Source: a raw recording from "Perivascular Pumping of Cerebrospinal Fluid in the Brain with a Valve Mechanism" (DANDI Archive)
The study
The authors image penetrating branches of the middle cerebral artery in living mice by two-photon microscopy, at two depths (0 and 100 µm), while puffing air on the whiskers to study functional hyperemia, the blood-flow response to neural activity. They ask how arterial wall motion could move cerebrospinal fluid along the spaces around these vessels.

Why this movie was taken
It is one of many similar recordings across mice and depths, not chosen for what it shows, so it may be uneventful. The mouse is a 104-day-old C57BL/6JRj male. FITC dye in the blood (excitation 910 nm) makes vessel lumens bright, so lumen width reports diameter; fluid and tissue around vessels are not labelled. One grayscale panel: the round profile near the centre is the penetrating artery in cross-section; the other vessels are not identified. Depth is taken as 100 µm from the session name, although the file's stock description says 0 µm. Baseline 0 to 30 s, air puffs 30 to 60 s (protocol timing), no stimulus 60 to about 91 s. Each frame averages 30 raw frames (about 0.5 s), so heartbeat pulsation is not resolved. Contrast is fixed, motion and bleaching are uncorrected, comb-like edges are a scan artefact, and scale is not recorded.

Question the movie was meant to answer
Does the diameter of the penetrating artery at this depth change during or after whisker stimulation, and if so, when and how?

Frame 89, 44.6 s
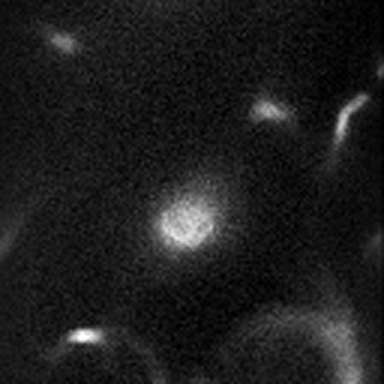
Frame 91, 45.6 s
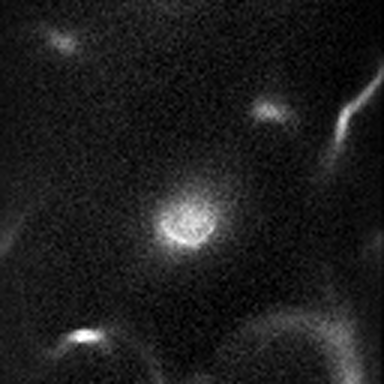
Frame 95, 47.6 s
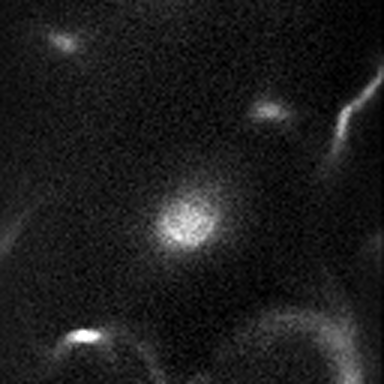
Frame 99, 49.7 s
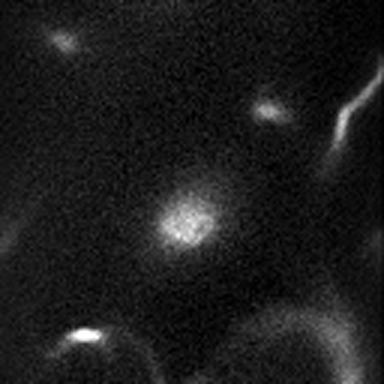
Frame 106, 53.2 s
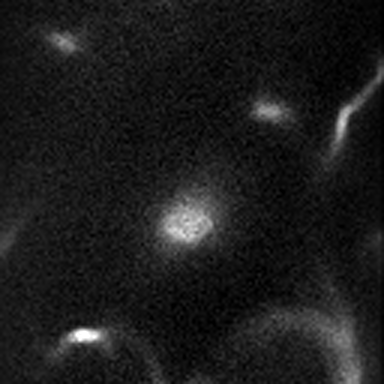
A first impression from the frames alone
The artery dilates a second time, nearly as much as the first, with no scheduled trigger. After peaking about 22% above baseline diameter at 35.0 s and falling to about 3%, the artery widens again from 43.6 s to about 20% at 45.6 s, then returns to baseline by about 55 s. The scheduled puffs have no marked event here. Neighbouring vessels do not widen, so this is probably a real smooth muscle relaxation. The peaks are about 10 s apart, close to the vasomotion period known from other work, so the puff may have set off a damped oscillation. However, the baseline shows no rhythm and no third peak appears near 55 s, which weakens that idea. A movement or arousal bout, or uneven puff delivery or neural adaptation and recovery, could also explain it. My notes record that another recording of this field has the first dilation but not the second, which favours a trial-specific cause.

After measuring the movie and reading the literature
Brain artery widens twice during one whisker stimulus
During 30 seconds of scheduled air puffs, a small artery diving into a mouse's brain widened by about a fifth, narrowed almost to rest and widened nearly as much again; a second widening appeared in 4 of 6 recordings (one of them weak), but in only 1 of 3 from this mouse, and its cause is untested.

What is missing comes first: no trigger log, body video, arousal state or calcium signal is in the record, so the cause of this event cannot be tested here, and axial motion was not measured.

Penetrating arteries feed the cortex and widen when nearby neurons become active. The artery of mouse 310, about 100 µm down, widened by 22% at 34.8 s during puffs scheduled from 30 to 60 s, relaxed to within about 3% of rest, and from 43.6 s widened again to 20% at 45.4 s. A line profile down the lumen gives +23, +6, +21 and +2% for first peak, trough, second peak and recovery. Three thresholds agree. There is no lateral jump or copied frame, and half-second averaging cannot make a ten-second event. Horizontal and ray profiles disagreed, but they missed the lumen centre and failed on the first dilation too. Neighbours look unchanged by eye only.

A later dilation appears in 4 of 6 recordings and 3 of 3 mice. Mouse 309 dilated 20% and then 22%; mouse 314 9% and then 12%, with a weak version at the surface. But only 1 of 3 recordings of mouse 310 has it, so it is not obligatory. First-to-second delays range from about 11 to 18.6 s, which argues against 0.1 Hz ringing, although two other recordings do carry more power in that band. All 3 large later dilations at depth fall in the puff window, a post hoc count; smaller rises outside it occur in 309 r2 and 310 r7.

Multi-phase dilation under 30 s puffs is already known. The nearest paper opened, in awake mice, shows an early and an astrocyte-dependent late phase, and a modelling paper describes two or three cycles in 30 s. What remains different is near-complete recovery between two similar dilations, which published averages could hide (inference).

Two ordinary rivals stay open. Movement and whisking dilate arteries, and puffs can provoke running at onset and offset, which would fit the 5% rise near 60 s. Or the puffs were interrupted: 3 of 4 second onsets lie between 48.5 and 50.9 s. The source paper could not be opened.

I judge the second dilation real, and slightly under even odds that it is a single-trial example of the known multi-phase response. Trigger logs would test interrupted puffs; body video would test movement.

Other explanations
1. Behavioural bout (whisking, running, arousal), about 27%. For: variable timing, trial specificity, brief whisking or movement dilates arteries, puffs prompted running at stimulus onset and offset in awake mice; unstimulated rises occur in 2 of 6 recordings (309 r2, 310 r7), and the +5% rise near 60 s would fit an offset reaction. Against: no lateral step at 43.5 s, though 0.5 s averaging hides brief movement; wakefulness is unknown.
2. Puffs delivered in bursts or interrupted and restarted, about 22%. For: only protocol timing exists; the first response decays while puffs should continue in every recording with a clear one (5 of 6); the second repeats its shape (r=0.92); 3 of 4 second onsets fall at 48.5-50.9 s. Against: the onset here is 43.6 s, and 2 of 6 have none. Not excluded.
3. Free 0.1 Hz vasomotion or ringing, about 4%. Against: 0.06-0.16 Hz holds 14% of baseline power in the main movie, no damping, no peak near 55 s, delays of about 11 to 18.6 s. For: that band holds more in other traces (309 r2 29% before and 52% after; 314 r7 63% and 42%), so rhythm is not absent from the dataset.
4. Focus or position artefact, about 2%. Against: main-movie lateral shift under 0.5 px and a separate profile. For: axial motion is unmeasured, and in 314 r4 the field shifts up to about 1.2 px together with both dilations, which could be cause or consequence in that recording.

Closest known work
PMC9780254 (opened), the nearest: awake mice, penetrating arterioles, 30 s whisker air puff, two-photon; dilation within 5 s and then a second phase reduced when astrocyte calcium is clamped; smooth-muscle calcium falls at about 2.5 s and again at 20-30 s. Same: vessel type, stimulus, two phases. Left as different: there the average rises progressively; here the vessel nearly returns to rest and re-dilates about as much, in single trials. PMC13138759 (opened): models arteriole dynamics and describes secondary dilations 10-15 s after onset of a brief response and 2-3 stepwise cycles in 30 s stimulation; closest in form, but mainly modelling, and that secondary dilation is smaller. PMC8802326 (opened): whisking and body movement dilate arteries. PMC9010417 (opened; search terms had no match): by its abstract, studies how locomotion affects evoked responses. PMC12567072 (opened): used only to locate the source paper. PMC10509587, PMC10500159, PMC3100929 and PMC10987236 could not be opened.

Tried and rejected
Splice or repeated frames: rejected, noise correlation at most 0.19. Lateral drift in the main movie: rejected. Threshold choice: rejected. Baseline 0.1 Hz rhythm: little power in the main movie, more in some others. The first reader's trial-specific account based on one absent replicate: incomplete, since two other mice show later dilations in their puff windows. Discarded for misplaced boxes: ray profiles, neighbour widths, sharpness, spot positions and capillary segment; capillary test and several line profiles; horizontal profile; neighbour region intensities in a check. Not run: axial motion, behaviour, trigger alignment. Ten literature searches located no paper reporting full-size, separated second dilations under constant puffs; this is not proof of absence.

